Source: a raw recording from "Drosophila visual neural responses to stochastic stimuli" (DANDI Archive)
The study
The authors alter ion channel expression in single cell types of the fly motion-detection circuit and ask how the timing of excitatory and inhibitory inputs sets the speed tuning of the direction-selective T4 and T5 cells.

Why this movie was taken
It is one of many recordings of Tm3 axons, excitatory medulla inputs to T4, in flies with RNAi against the potassium channel slowpoke, RNAi against the calcium channel cacophony, or no listed manipulation. This living female carries slowpoke RNAi in Tm3. Two-photon imaging (930 nm) of the optic lobe; one grey panel shows GCaMP6f, brighter when calcium rises. Visual stimuli were used in the session, but what was shown in this clip, and when, is not stored. The clip is a 59.69 s excerpt (195 frames, each averaging 4 raw frames, about 0.31 s apart by the stated 13 Hz rate; the series header says 3 Hz, taken as an error). Averaging hides faster changes. Frames appear already motion-corrected, so black margins and jumps can occur; 13 badly shifted raw frames were moved back with lost parts black. Smoothing 1 px, fixed contrast, no bleaching correction. Horizontal stripes or uniform flicker are probably stray stimulus light. Scale and orientation unknown. It was not chosen for its content and may be uneventful.

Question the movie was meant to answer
Does the calcium signal in these Tm3 axons change during the clip, and if so where, when and how fast?

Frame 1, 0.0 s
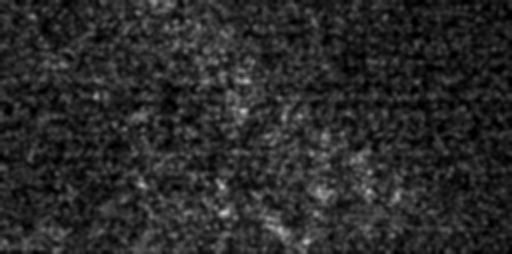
Tm3 neurons carry brightness-increase (ON) signals through the fly's medulla. Other work shows that light hyperpolarizes their main input, L1, whose glutamate is inhibitory, so Tm3 depolarizes when light rises because L1 inhibition is relieved, with GABAergic inhibition also shaping ON responses (PMC6845231). Tm3 output in the deep medulla reaches T4 dendrites and is probably excitatory, since Tm3 is cholinergic (PMC5435463). Depolarization opens voltage-gated calcium channels, including cacophony, and the calcium that enters drives transmitter release. Slowpoke, a potassium channel opened by voltage and calcium together, normally helps to repolarize the membrane. Knocking it down in Tm3 could therefore prolong or reshape the calcium response, and shift when excitation reaches T4 relative to its other inputs. That timing is what the study links to T4 speed tuning, though one clip without a matched control and a known stimulus cannot show the effect.

At the start, the Tm3 axons report only weak GCaMP6f signal. A few small, slightly brighter patches form a loose, broken band across the neuropil, probably clusters of terminals or axon swellings in neighbouring columns, but individual axons cannot be traced. Low calcium would give this dimness, as would sparse indicator expression, and photon noise makes single bright specks unreliable. One frame cannot separate resting fluorescence from activity, so it serves as a reference: a real response should brighten the same patches over successive frames.

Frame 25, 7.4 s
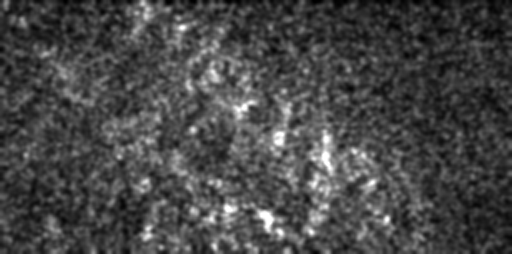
The Tm3 axons enter a calcium response, after staying near their starting level for about 5 s. Sites along the band creep up from 5.2 s, about double at 6.2 s, and reach nearly three times their resting level at 6.5 s, with the lowest terminals, the adjoining chain and mid-band patches bright together. Many fall back partway by 7.1 s and load again by 7.4 s, when the higher patches and short elongated segments that look like stretches of axon join them. The same sites that were faint at the start brighten twice, which favours calcium entry at existing terminals over photon noise.

Fluctuation this quick suggests drive that is itself changing. Stray light, a fairly steady striped pattern at first, becomes irregular from about 4 s, with broad bright and dark bands that differ from sample to sample, so a varying stimulus has probably begun. Brightness increases would relieve Tm3 of L1's inhibition and open its calcium channels, with neighbouring columns responding unequally. Raised haze at 7.4 s accounts for some brightening outside the band but not the strong local patches, and surround-corrected signal rises too. Whether slowpoke loss prolongs any of this cannot be judged here.

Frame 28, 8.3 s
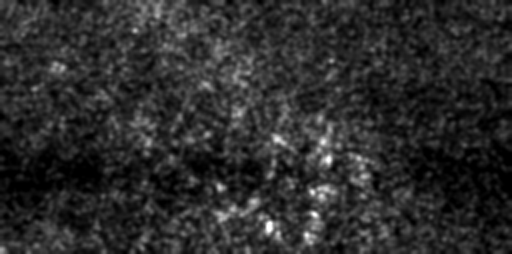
The Tm3 axons are probably beginning to lose calcium, at different rates in different places. Two patches in the middle of the band are still bright at 7.7 s, one of them very strongly, but both are much weaker at 8.0 s and have not recovered their strength by 8.3 s. The lowest terminals hold their signal longer: the brightest is still strong at 8.0 s and has only shrunk by 8.3 s, while a cluster beside it stays visible throughout.

Once depolarization weakens and calcium channels close, pumps, exchangers and buffers would lower calcium within fractions of a second, and GCaMP6f adds its own lag. The uneven fall could mean that columns receive different visual input or are driven at different moments. Falling stray light lowers the whole background, exaggerating the decline, and the patches' changing outlines suggest slight tissue movement or focus change. The lingering signals therefore cannot be credited to slowpoke loss.

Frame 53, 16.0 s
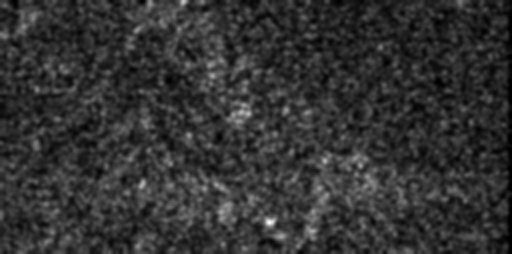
The Tm3 axons load with calcium once more and then clear it down to rest. The decline under way at 8.3 s bottoms out at 8.9 s. From 9.2 s sites along much of the band, including mid-band and some higher patches, brighten again, and by 9.5 s the average signal is more than twice its resting level, strongest in the lowest terminals and the chain. The background is not raised, so stray light cannot explain this. The signal sags slowly to 10.2 s, drops to just above rest by 10.5 s and is fully at rest by about 12 s, which fits drive ending, calcium extrusion and GCaMP6f decay.

At 9.2 s the stray light also changes: the irregular bands give way to regular stripes whose overall level hardly varies, as if a varying stimulus had ended and a constant screen returned. The last peak begins at this switch, so it could be an ON response to the step back to steady light. Tm3 then rests while the screen stays constant.

Irregular light resumes at about 14.2 s. A mid-band patch is clearer at 14.8 s, and by 15.7 to 16.0 s the lowest terminals are well above their resting scatter, so weak calcium entry has probably begun again.

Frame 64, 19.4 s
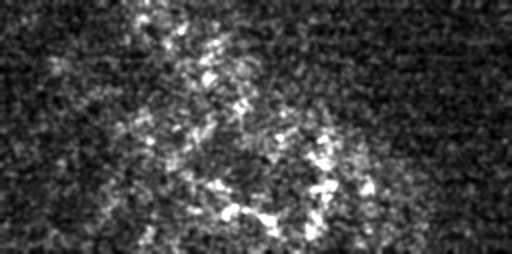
The Tm3 axons give two calcium responses within two seconds, the second recruiting almost the whole band. Signal has been building slowly since about 16.3 s under irregular stray light. Between 17.2 and 17.8 s terminals brighten together to about three times rest, not only the lowest ones but also the chain, mid-band and higher patches. Much of this is gone by 18.2 s. Between 18.8 and 19.4 s the axons load again, reaching nearly four times rest, with the lowest terminals and the chain beside them strongest.

Many of these sites were already faintly visible from 16.6 s, so calcium entry at existing terminals is more likely than new axons drifting into focus, although some movement could add to it. Stray light cannot explain the local contrast, because the neuropil beyond the band stays comparatively dark.

The larger response has a plausible trigger: stray light is very low at 18.8 s and returns as steady stripes at 19.1 s, so the eye may have seen a step from dark to constant light. That is an ON signal of the kind Tm3 carries, though the stimulus itself is unknown.

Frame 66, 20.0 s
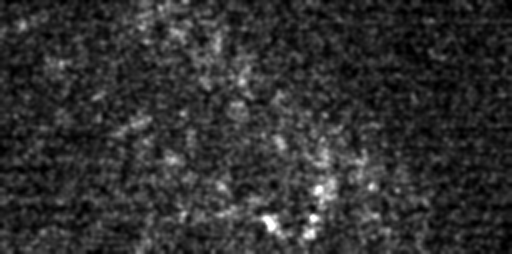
The Tm3 axons lose about half of this calcium signal within 0.6 s, so the band-wide response is a brief transient, with calcium entry ending soon after the peak. The higher terminals weaken first: they have already lost much of their signal by 19.7 s and about two thirds by 20.0 s, while the brightest of the lowest terminals has barely changed. Its neighbour, similarly bright at the peak, has fallen by about three quarters at 20.0 s, and a few sites in the adjoining chain persist.

This fits drive ending, followed by calcium extrusion and GCaMP6f decay. The slow sites may carry more indicator, hold more calcium or receive longer drive, and the brightest of them reaches the top of the display scale, which hides the first part of its fall. Patch outlines shift between samples, so slight movement out of focus may exaggerate some losses. The regular stripes that returned with the peak mark steady stray light, so Tm3 is relaxing while the screen is probably constant, as expected of a cell that signals change. The fall gives no clear sign of prolonged calcium, though without a control it cannot rule out a slowpoke effect.

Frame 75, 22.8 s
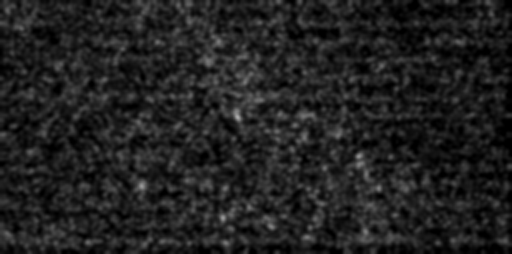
The Tm3 axons finish clearing calcium from the band-wide response and settle at their resting level. The terminals that lingered at 20.0 s are next to fall: two of the lowest remain distinct at 20.3 s, but by 20.9 s they are faint and the adjoining chain is only a weak trace. The full fall from the peak therefore takes about 1.5 s.

This tail probably combines waning depolarization, calcium extrusion and GCaMP6f decay, with later or longer drive possible at the slowest sites. A few weak sites, such as one mid-band and one toward the far side of the lower band, recur in place through 22.8 s, so the tissue has not simply left the field, though a slight focus shift is possible. The stray light stays striped and almost constant from 20.9 to 22.8 s. The axons are therefore quiet while the screen is probably steady, which fits a pathway that responds to brightness increases rather than to constant light.

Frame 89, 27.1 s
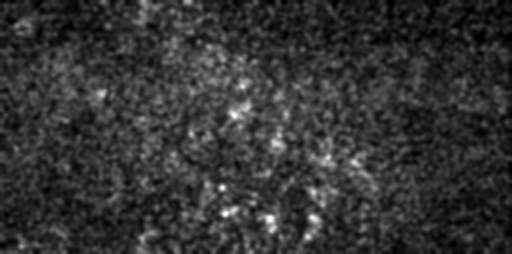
The Tm3 axons load with calcium again, first at scattered terminals and then along much of the band. The stray light turns irregular again at 24.3 s, about 10 s after it last did, so a varying stimulus has probably restarted. One of the lowest terminals brightens at 24.9 s but is weaker by 25.5 s, and its neighbour takes over by 26.5 s. At 26.8 s that neighbour is intense and all the lowest terminals are bright together. By 27.1 s the average signal is about twice rest, with mid-band patches joining as the lowest group and chain ease slightly.

Several of these sites were faintly present at 22.8 s, which favours renewed calcium entry at existing terminals, probably as brightness increases relieve Tm3 of L1's inhibition. The staggered start may mean that a changing stimulus reached columns at different moments. Stray light also rises at 26.8 to 27.1 s, but cannot create the compact patches.

The record is displaced at 24.3 s, just as the light changes. The fly may have moved, or image alignment may have failed on the altered light, so this is not evidence of a change in behaviour.

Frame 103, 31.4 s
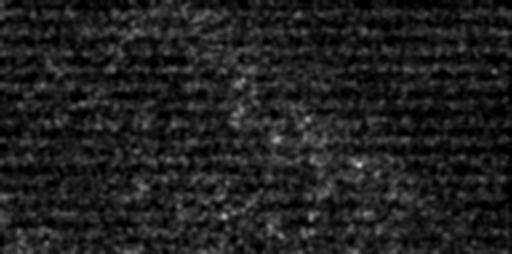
The Tm3 axons reach one band-wide peak, dip, and then give an even stronger response that clears within about 1.5 s. At 27.4 s the lowest terminals, the chain, mid-band and higher patches are bright together, at nearly three times rest. Most weaken by 27.7 to 28.0 s, although one of the lowest stays bright. Signal recovers partly from 28.3 s, and by 29.2 s the low terminals are intense, together with a column of bead-like swellings and higher patches. Beads lit along a column suggest that calcium rises along much of an axon's arbor, as depolarization spreading through it would produce. The signal is still high at 29.5 s, drops sharply by 29.8 s and is nearly at rest by 30.8 s, much like the decay after 19.4 s.

The irregular stray light ends at 29.2 s, when steady stripes return, as they did near 9.2 and 19.1 s. Each time a Tm3 peak comes within about 0.3 s, and calcium then falls to rest under constant light. A repeating stimulus, roughly 5 s varying and 5 s steady, is therefore much likelier than spontaneous activity, and predicts another peak near 39 s.

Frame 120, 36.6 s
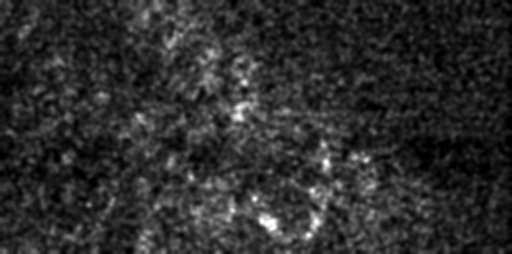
The Tm3 axons stay near resting calcium for about 3 s, then begin a new response that probably opens another bout of visual drive. From 32.3 to 33.8 s only weak patches persist under steady striped light. The light turns irregular at about 34.2 s. At 34.8 s low terminals and mid-band patches brighten to about 1.7 times rest, dimming by 35.7 s. Stray light rises at 34.8 s too, but the local signal stays raised at 35.1 to 35.4 s after most of that extra light has gone, so a small calcium rise is likelier than haze.

Between 36.3 and 36.6 s the lowest terminals, the adjoining chain and several mid-band and higher patches brighten together to more than twice rest, most of it within a single sample. Their surroundings remain comparatively dark, and the lowest group was faintly outlined at 33.8 s, so renewed calcium entry is likelier than new tissue, although a focus shift may contribute.

This rise comes about 2.4 s after the light turned irregular, much as the low-terminal rise at 26.8 s did in the previous bout. That strengthens the case for a repeating stimulus, and the stronger peak predicted near 39 s remains to be tested.

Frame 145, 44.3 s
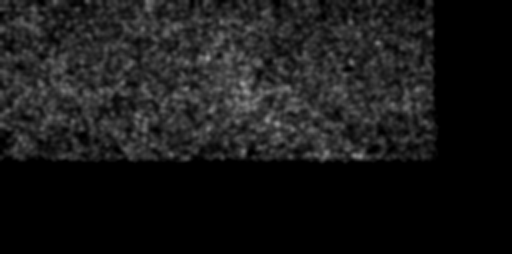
The Tm3 axons keep fluctuating for about 2 s and then give the band-wide peak predicted near 39 s, before clearing to rest. After 36.6 s the signal climbs to nearly three times rest at 36.9 s, dips at 37.2 s, recovers at 37.5 s under little-changed background, and sags by 38.5 s to well under its peak. At 39.1 s one of the lowest terminals is bright again while much of the chain stays dim. By 39.4 s, one sample later, the lowest terminals, the chain, mid-band swellings and higher patches are all bright, at about three times rest, the strongest activity of this bout. The stray light becomes striped and steady in the same sample without getting brighter overall, so it cannot account for the compact patches.

Most sites weaken from 39.7 s, but one of the lowest terminals is still as bright at 40.0 s. Only two low terminals stand out at 40.6 s, and traces remain by 41.8 to 43.1 s, consistent with drive ending and calcium being extruded. The timing strongly supports a cycle of about 10 s, with the largest response as varying light gives way to steady light.

At 44.3 s, as the light turns irregular again, the record is displaced and the lowest terminals are lost, because the fly moved or alignment failed, so their calcium cannot be judged.

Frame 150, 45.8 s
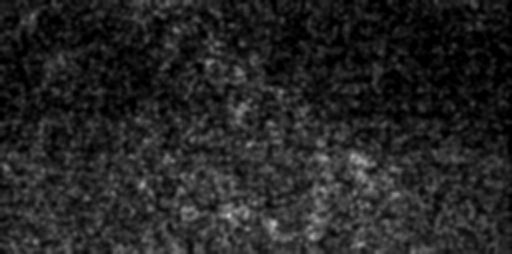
The Tm3 axons stay close to resting calcium, with one weak, brief rise at sites that responded earlier. From 44.6 s the lowest terminals are back in the record, in roughly their old arrangement, so the displacement at 44.3 s was brief. A mid-band site and a few low terminals stand out faintly at 45.2 s. At 45.5 s low terminals and several mid-band and higher sites are clearer, at about one and a half times rest while the background is no higher than usual, so weak calcium entry is likelier than haze. By 45.8 s the local signal has nearly returned to rest, although a raised, banded background makes the low cluster look broader.

Stray light has been irregular since 44.3 s, so a varying stimulus is probably on, and Tm3 has not yet followed it strongly. Weak brightening came at a similar stage near 34.8 s, and a clear rise followed about two seconds later. If the roughly 10 s cycle holds, a clear rise along much of the band should follow near 46 to 47 s.

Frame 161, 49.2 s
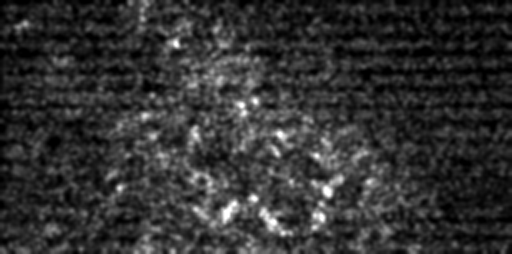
The Tm3 axons produce two calcium responses separated by a brief return nearly to rest, as the repeating-stimulus guess predicted. By 46.2 s, within a single sample, terminals brighten along much of the band: the lowest terminals, mid-band and higher patches together, with the chain following at 46.5 s. The average is more than twice rest. The higher patches weaken by 46.8 s, but many low, chain and mid-band sites stay at about twice rest until 48.3 s, so drive probably continues or recurs. Little stands out at 48.6 s.

Calcium then rises again within about 0.6 s, and at 49.2 s the lowest terminals and chain are intense, with mid-band sites bright too. Stray light, very low at 48.9 s, returns as steady stripes at 49.2 s, so a step from dark to constant light may be the trigger. The stripes themselves cannot create such compact patches, though a focus shift may contribute.

Band-wide activity near 19.4, 29.2, 39.4 and now 49.2 s, each time as the light becomes steady, makes a cycle of about 10 s very likely. The low point at 48.6 s shows that these terminals can shed most of their calcium signal when drive lapses, despite slowpoke RNAi.

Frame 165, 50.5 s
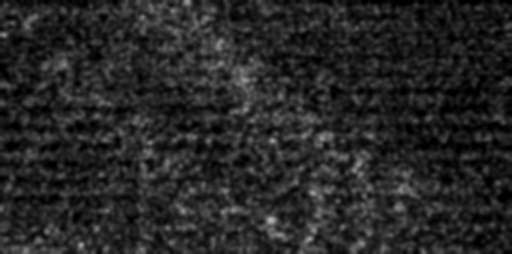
The Tm3 axons reach their peak of this second response at 49.5 s, then clear most of the calcium within about a second. At 49.5 s the higher and mid-band patches join the already bright lowest terminals and chain, lifting the average to nearly four times rest. The lowest group had almost its full signal at 49.2 s, when the higher and mid-band sites had only about half of theirs or less, so they lag by roughly one sample. Columns receiving the light change at different moments, or in different strength, could cause this. Nothing so clear was seen in the otherwise similar response at 19.4 s, and the tissue shifts slightly here, so the order may not be a fixed property of the cells.

Many sites have weakened by 49.8 s, and by 50.2 s little stands out except one of the lowest terminals, which is itself faint by 50.5 s. Stray light is steady meanwhile, so this fits ON drive ending, then calcium extrusion and GCaMP6f decay. The last terminal was also among the brightest, so it may simply hold more indicator or calcium. The quick recovery again gives no clear sign of calcium prolonged by slowpoke RNAi, though a control is needed.

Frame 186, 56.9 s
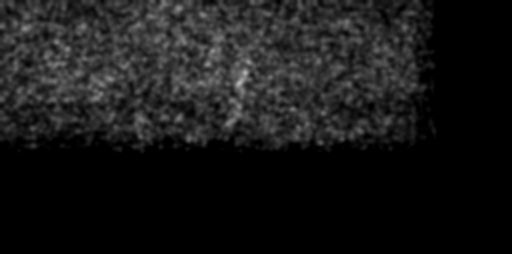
The Tm3 axons stay at resting calcium for about 4 s, then begin a modest, unsteady response as another varying stimulus probably starts. From 50.8 to 54.2 s only weak sites recur along the band, isolated bright specks do not persist, and the stray light is striped and almost constant. It turns irregular at about 54.2 s. At 55.4 s mid-band, low and chain sites rise briefly to about 1.7 times rest. They look dim at 55.7 s, a nearly dark sample that hides part of the signal. By 56.0 to 56.3 s higher, mid-band and chain sites and the lowest terminals are raised together, at less than twice rest. Raised stray light at 56.0 s lifts the surrounding neuropil but cannot make such compact patches, although a focus change may add to them. By 56.6 s the signal is already weakening.

The rise comes about 10 s after the one at 46.2 s, so it extends the series and supports recurring visual drive with calcium entry, but it is weaker than its predecessor.

At 56.9 s the record is displaced and the lowest terminals and much of the chain are lost, because the fly moved or alignment failed. A short axon-like segment remains visible mid-band, but the rest of this decay cannot be judged.

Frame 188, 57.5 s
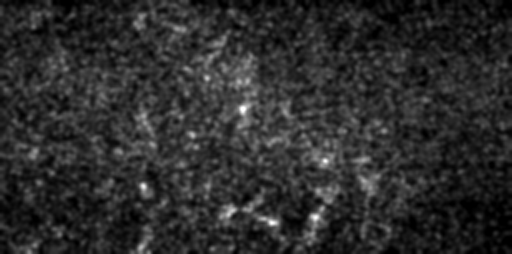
The Tm3 axons carry moderately raised calcium, about twice the resting signal, and have probably loaded it again after the weakening at 56.6 s. By 57.5 s the tissue lost at 56.9 s is back, and several low terminals, short axon-like segments joining them, and two mid-band sites stand out against darker neuropil, so stray light cannot explain them. The lowest terminals now exceed their level at 56.0 to 56.3 s. The sample at 57.2 s cannot settle whether calcium dipped between: it combines very low stray light with the tail of the displacement, so it is dim everywhere.

Stray light is still irregular, so new brightness increases could have reopened calcium channels. This is well below the band-wide peaks, which reach three to four times rest, and it comes before the next return of steady light expected near 59 s. The sharply outlined segments suggest that a slightly different plane may also be in focus. The signal cannot be credited to slowpoke RNAi.

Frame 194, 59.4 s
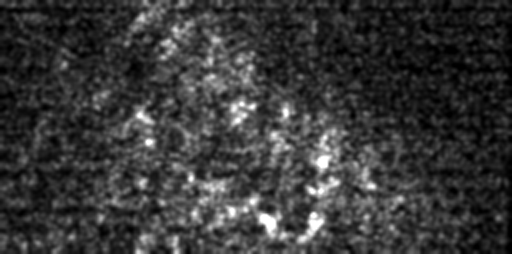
The Tm3 axons load with calcium twice in quick succession, the second time along most of the band and close to the peak expected near 59 s. Signal climbs from 57.5 s to nearly three times rest at 58.5 s, with the low terminals, chain and mid-band bright and the higher patches raised too. It falls to about twice rest by 59.1 s. By 59.4 s, one sample later, the lowest terminals are intense, and the chain, mid-band and higher patches are bright, at more than three times rest. Surrounding neuropil stays dark and striped, so stray light cannot explain this, although focus may contribute.

Steady stripes return at 59.1 s, just before the final rise. Strong band-wide activity has now come at 19.4, 29.2, 39.4, 49.5 and 59.4 s, each within about 0.3 s of that switch from irregular to steady light. This supports a repeating stimulus that drives Tm3, probably by relieving it of L1's inhibition as brightness rises. The response is still at its height, so it says nothing yet about prolonged calcium under slowpoke RNAi.

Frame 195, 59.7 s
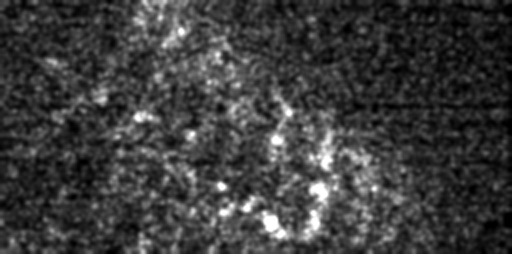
The Tm3 axons still hold high calcium along much of the band as the clip ends, but neighbouring sites are diverging. The lowest terminals and the adjoining chain remain intense at 59.7 s, while a mid-band cluster that was bright at 59.4 s has almost sunk into the neuropil. Close to it, other mid-band swellings are as bright as before or brighter, and one compact spot near the low terminals newly stands out.

Columns driven at slightly different moments would produce this mix, with calcium entry ending in some axons while it continues in others. Changed outlines mean a small focus shift could swap which swellings are seen, so the cluster's loss cannot be timed as decay. The average signal has not fallen, and the clearing that followed earlier peaks lies beyond the clip.

Across the clip, Tm3 calcium rises repeatedly, often within 0.3 to 0.6 s, and mostly clears within one to two once the light is steady, but without a matched control this does not reveal what slowpoke RNAi changed.

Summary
Tm3 axons carry brightness-increase signals to T4. Other work shows that light hyperpolarizes L1, relieving Tm3 of glutamatergic inhibition (PMC6845231), and that Tm3 probably excites T4 with acetylcholine (PMC5435463). Slowpoke normally helps repolarize the membrane, so RNAi might prolong calcium signals.

Here the axons start near resting calcium. They load at 6.5 s, fluctuate with peaks near 7.7 and 9.5 s, and are at rest by about 12 s. Similar bouts recur about every 10 s. The main early rises come near 17.8, 27.4, 36.9, 46.2 and 56.0 s (weak, stronger at 58.5 s); band-wide peaks close the bouts at 19.4, 29.2, 39.4, 49.5 and 59.4 to 59.7 s. The stray light follows the same cycle: irregular for about 5 s, from near 4, 14, 24, 34, 44 and 54 s, then striped and almost constant for about 5 s, from near 9, 19, 29, 39, 49 and 59 s. Tm3 is active in the first phase, peaks at the switch and rests in the second. This very probably reflects a repeating visual stimulus, though its content is not recorded. Clips from other Tm3 recordings, including two control flies, show a similar alternation of about 10 s, so the rhythm is not a product of slowpoke RNAi.

The record is displaced near 24.3, 44.3 and 56.9 s, by fly movement or failed alignment, and focus changes may alter individual patches. Calcium is still high in many terminals when the clip ends.

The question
Yes, the calcium signal changes. It rises repeatedly at terminals along much of the band, most strongly in the lowest terminals and adjoining chain. Comparing 0.0 and 51.1 s with 19.4, 39.4 and 49.5 s shows this: the same sites reach three to four times their resting signal while the neuropil beyond the band stays darker, so stray light alone cannot explain it. The clearest rises take about 0.3 to 0.6 s; about half the signal is lost in the 0.6 s after 19.4 s, and most clears within 1 to 1.5 s. True kinetics remain uncertain because of averaging, GCaMP6f lag, focus shifts and some clipping of the brightest sites. The slowpoke effect is not shown: the stimulus is unknown and decay was not compared with matched controls.

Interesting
1. In five of six bouts a strong band-wide peak comes within about 0.3 s of the return to steady light. A step up from a dark last stimulus frame could explain it, since stray light was very low just before 19.1 and 49.2 s, but not before 29.2 s. Confidence in the timing is high; in the cause, low. Recording the screen with a photodiode and ending the stimulus at different brightness levels would test it.

2. Within each irregular phase calcium rises and falls in fractions of a second, but follows the average stray light only weakly. Each column may respond to local contrast rather than total light, or the sampling may be too slow. Confidence is moderate in the fluctuation, low in the explanation. Faster imaging with a known stochastic stimulus would give each terminal's temporal filter, and could test whether the lowest sites' lead at 49.2 s is more than chance.

3. One of the lowest terminals repeatedly outlasts the rest: 0.6 s after the peaks at 19.4, 29.2, 39.4 and 49.5 s it keeps at least about two thirds of its signal, while a mid-band site keeps a quarter or less. It may hold more indicator, receive longer drive or clear calcium more slowly, and clipping at its peak may exaggerate the effect. Recurrence is fairly sure; the mechanism is unknown. A calcium-insensitive red marker would correct for expression and focus, and matched flashes in control and slowpoke RNAi flies would compare decay.

